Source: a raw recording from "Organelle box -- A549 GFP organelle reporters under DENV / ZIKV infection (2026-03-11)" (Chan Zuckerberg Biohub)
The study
Live A549 human lung adenocarcinoma cells, each well carrying one GFP-tagged organelle marker, were imaged in 3D every 6 h on a spinning-disk confocal, either uninfected (two wells) or with Dengue or Zika virus.

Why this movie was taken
It is one of 9 Zika fields (well D5) filmed with GFP-tagged EDC4, a marker for P-bodies; 9 Dengue and 17 uninfected fields share marker, layout, scale, frame spacing and fixed contrast. The collection allows comparison of organelle markers across conditions; this field was not chosen for what it shows. Left panel: EDC4-GFP, maximum projection that may not span the whole cell depth, gamma 0.7, brightest parts can saturate. Right panel: label-free phase, one plane, same field. Scale 0.353 µm per pixel. Only 4 frames, at 0, 6, 12 and 18 h after the first; filming began a few hours after virus was added, exact delay and dose not given. No channel reports which cells are infected. Cells can move, divide or detach unseen between frames. No correction for bleaching, drift or focus was added. Fields of one well may overlap and are not independent replicates.

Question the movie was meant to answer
In a well given Zika virus, do the EDC4-GFP distribution and the cells' appearance change over 18 h, and if so, how and in which cells?

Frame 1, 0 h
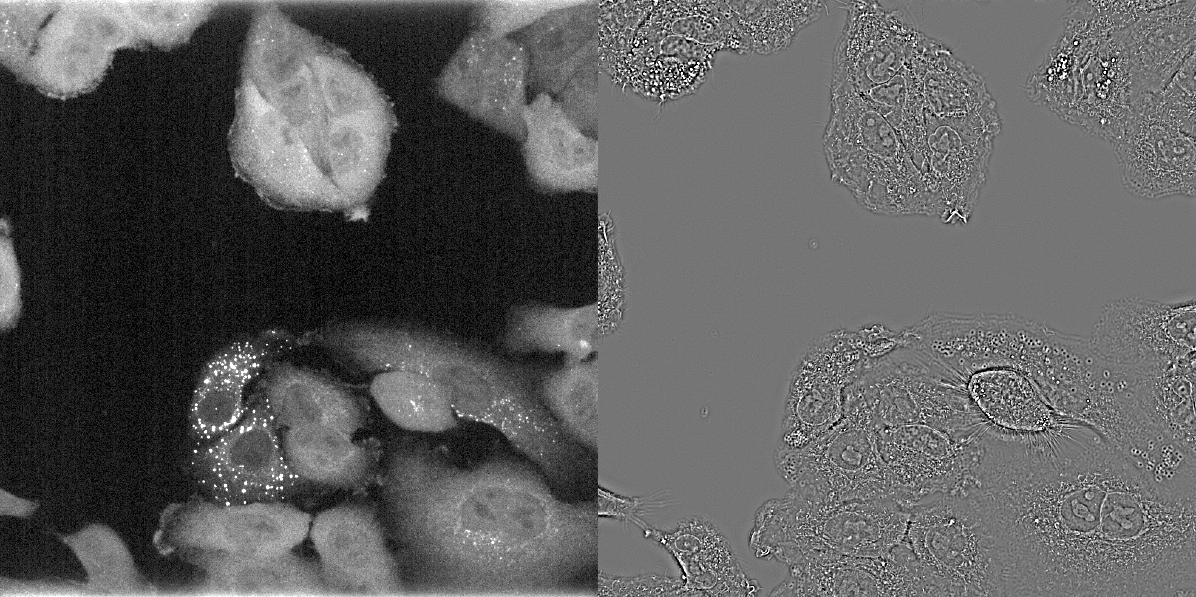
EDC4 is a scaffold of the mRNA-decapping machinery: it forms tetramers thought to recruit the decapping enzyme DCP2 and its regulators (PMC13103063), and it condenses with silenced mRNAs into P-bodies, droplet-like cytoplasmic granules that exchange protein with the surrounding cytosol. Zika virus copies its RNA genome in the same cytoplasm, on remodelled ER. In other work, flavivirus RNA stalls the decay nuclease XRN1, and infection can disrupt P-bodies (PMC3939463). The experiment asks whether that balance between soluble and condensed EDC4 shifts here.

The cells already differ widely. Two neighbours at the edge of the lower cluster hold dozens of bright EDC4 granules around dark nuclei, with comparatively little signal between them, so much of their EDC4 is condensed. Most others, including the compact upper island, carry mainly diffuse EDC4-GFP with few, faint granules; a large, apparently binucleate cell and a spread cell are intermediate, the former with its granules near the nuclei. One cell at the right of the lower cluster has a single large EDC4 focus instead. Virus is not needed for the granule-rich state: an uninfected well of this experiment also starts with two adjacent cells of this kind. A reporter or clonal difference, stress or cell-cycle state could explain it.

Most cells are flat, with intact nuclei and nucleoli in phase. One is contracted, with fine retraction fibres, and some contain many round vesicles or droplets. With virus added hours earlier, this is not an uninfected baseline.

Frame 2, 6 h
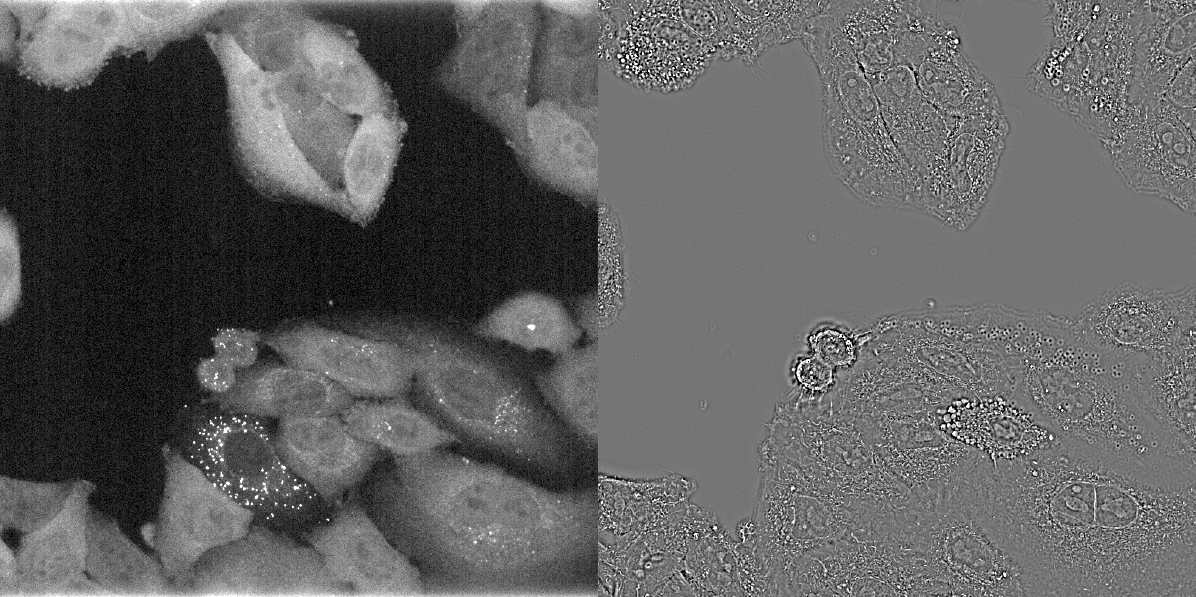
The condensed state of EDC4 persists in one granule-rich cell but apparently shifts in the other. The lower of the two bright neighbours is still flat, with dozens of granules around an intact dark nucleus, so over 6 h it shows no loss of P-bodies. The upper one is no longer there as a spread cell. Near its old position sit two small, rounded, touching cells, both carrying granules, most likely its daughters just after division. Together they hold about 24 resolvable granules, against about 80 in the earlier cell, and these are dimmer, while the diffuse signal between them is roughly a third brighter. In other work P-bodies disassemble as cells enter mitosis and reform from late cytokinesis (PMC3534667), so partial release of EDC4 fits, although rounding also thickens the cytoplasm and lifts that background. Division itself was not seen, and a dying, fragmenting cell remains possible.

The contracted cell has probably respread into a spindle packed with round vesicles. The single large EDC4 focus at the right of the lower cluster is still present, probably in the same cell as at 0 h, so it outlasts 6 h; its nature is unclear. Most others remain diffuse, so no field-wide response to virus is evident.

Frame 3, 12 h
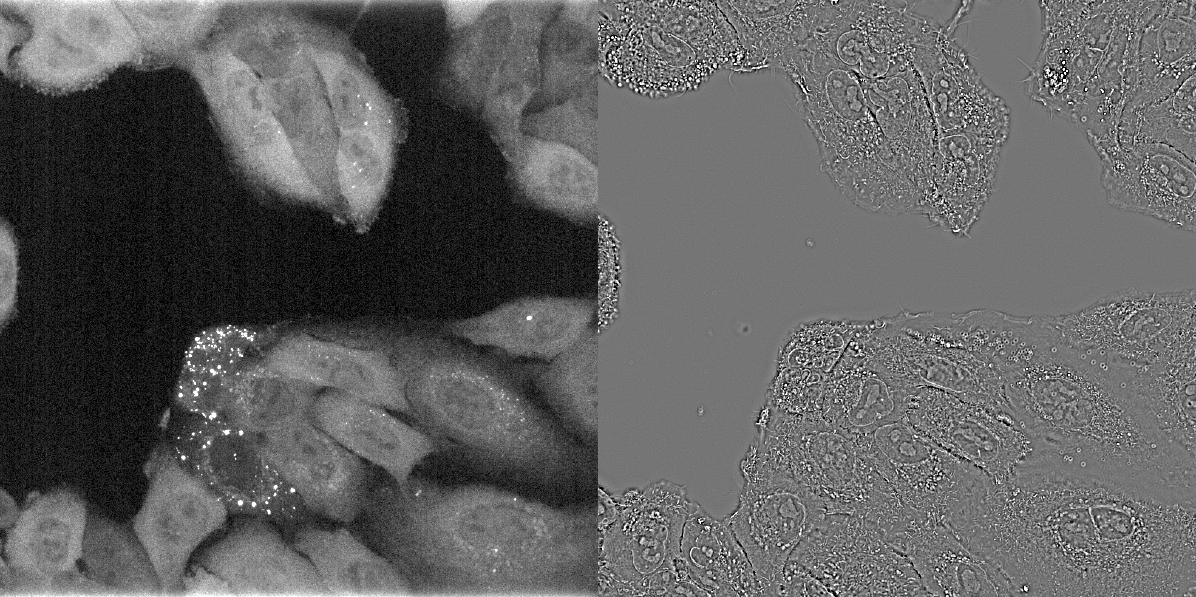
The two small rounded cells have reattached and flattened against the cluster edge, which strengthens the reading that they were daughters of a recent division and makes death unlikely. Their EDC4 is again strongly condensed: some 65 bright granules, more and brighter than at 6 h, crowd around dark nuclear areas, and the diffuse signal has fallen back to the 0 h level. P-bodies probably regrew as the daughters re-entered interphase, as in other dividing cells (PMC3534667), though thinner cytoplasm also sharpens granules. In phase the upper daughter shows several rounded compartments where a single nucleus is expected; a lobed or split nucleus, or vacuoles, could look like this.

Their lower neighbour now holds less than half its 6 h granules, about 40, around an intact nucleus. A few are larger and brighter, but the typical granule is unchanged and total granule signal has roughly halved. Fusion or ripening could enlarge a few; the net loss also points to partial disassembly, loss of protein, or granules leaving the imaged depth, and 6 h steps cannot separate these.

Elsewhere, the right side of the upper island has gained a few distinct granules, while perinuclear granules have thinned in the spread and binucleate cells, perhaps partly through focus. Faint granules thin with time in two uninfected fields as well, so this need not be viral. The vesicle-packed spindle cell has largely lost its vesicles and flattened, so that state was reversible.

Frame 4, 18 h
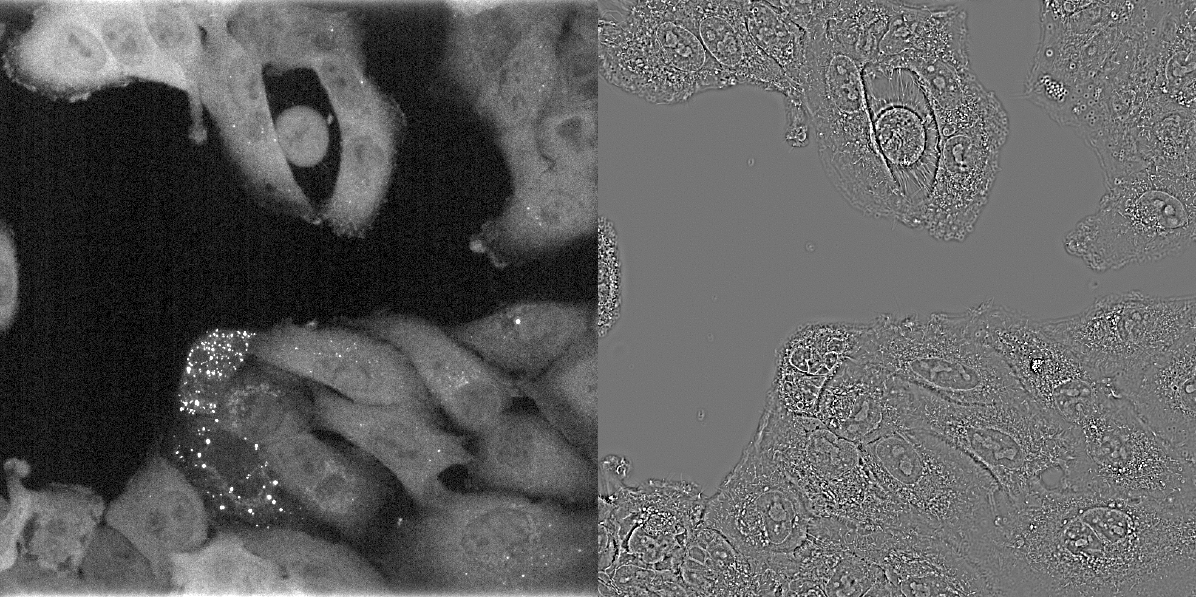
A cell in the middle of the upper island has rounded up, most likely to divide. Flat at 12 h, it is now a sphere about 20 µm across, tethered by straight retraction fibres across the space it vacated. Its EDC4-GFP is diffuse, with no dark nucleus and only a faint darker bar across the middle, as expected if the nuclear envelope has broken down and aligned chromosomes exclude the protein. Few granules were visible beforehand, so this cell cannot test mitotic P-body dissolution.

The spread cell of the lower cluster has apparently divided: two smaller cells, each with its own smaller nucleus, now occupy its place. One keeps a patch of faint granules beside the nucleus and the other is mainly diffuse, so few distinct P-bodies are visible in either. The granule-rich daughters stay strongly condensed. Their lower neighbour keeps about 34 granules, so the drop at 12 h did not progress to loss. The granules gained on the upper island's right side have mostly faded.

A cell at the lower left edge, evenly filled with EDC4-GFP at 12 h, now has several EDC4-poor spaces around its nucleus. They could be vacuoles or gaps opened from its neighbours. Another field of this Zika well shows heavily vacuolated cells by 18 h, and Zika causes vacuoles in other human cells (PMC9555206), so an early viral effect is possible here but unproven.

Over 18 h, cell-to-cell differences and apparent divisions dominate; no P-body loss or damage runs through the whole field.

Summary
EDC4 helps hold the decapping machinery together and exchanges between cytosol and P-bodies, so its pattern reports how much of this machinery is condensed. At 0 h two neighbours in the lower cluster concentrated EDC4 in dozens of granules, while most cells kept it largely diffuse. By 6 h the upper one had apparently been replaced by two small, rounded, touching cells, probably its new daughters, with fewer, dimmer granules (about 24 in the pair, against about 80 before) and brighter diffuse signal. By 12 h these had flattened and held some 65 bright granules, still present at 18 h. The lower neighbour stayed flat throughout; its granules rose from about 66 to 91 by 6 h, then fell to about 40 at 12 h and 34 at 18 h, a few of them larger. A contracted cell at 0 h had probably become a vesicle-packed spindle by 6 h, then largely cleared and flattened by 12 h. By 18 h the spread cell had apparently divided into two, an upper-island cell had rounded, probably in mitosis, with diffuse EDC4, and a lower-left cell showed new EDC4-poor spaces around its nucleus. Most other cells stayed flat, with intact nuclei.

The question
Partly. EDC4 distribution and cell shape changed in individual cells, but no shared change ran through the field. The clearest changes were in the apparent daughters (fewer granules at 6 h, strong condensation at 12 and 18 h) and their lower neighbour (fewer, a few larger granules from 12 h). Perinuclear granules in the spread and binucleate cells thinned, but faint granules also became fewer in two uninfected fields. The granule-rich state does not need virus: one uninfected field begins with two such cells and shows four together by 6 h, still granule-rich at 18 h. Rounding at 6 and 18 h fits division. The best candidate for damage is the lower-left cell at 18 h; another field of the same Zika well contains clearly vacuolated cells by then, but here vacuoles and gaps cannot be told apart. The movie cannot attribute any of this to Zika, because infection is unmarked and the first frame follows virus addition.

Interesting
1. The granule-rich state may be inherited. Both apparent daughters condensed EDC4 strongly while most adjacent cells did not, and a similar cluster grew from two to four cells without virus. In other dividing cells P-bodies disassemble, and daughters keep no memory of the mother's P-body number (PMC3534667), so a lasting difference in reporter level or in the cell clone explains this better than carried-over granules. The pattern is clear, the lineage fairly likely. Test: image every few minutes through division, then stain endogenous EDC4, DCP1A and viral RNA.

2. One cell on the right of the lower cluster carried a single large EDC4 focus at 0 h, and what appears to be the same cell kept one through 18 h. It could be an unusually stable P-body, an aggregate of tagged protein or a centrosome-associated body. Persistence is moderately sure, identity unknown. Test: photobleaching recovery, with DCP1A and pericentrin staining.

3. Between 6 and 12 h the lower neighbour lost more than half its granules and about half its total granule signal, while a few became larger. Fusion or ripening alone would not readily explain the lower total, although saturation and limited imaging depth could hide some protein. The change is clear, the mechanism unresolved. Test: rapid full-depth imaging with granule tracking and total-intensity measurement, in infected and uninfected cells.

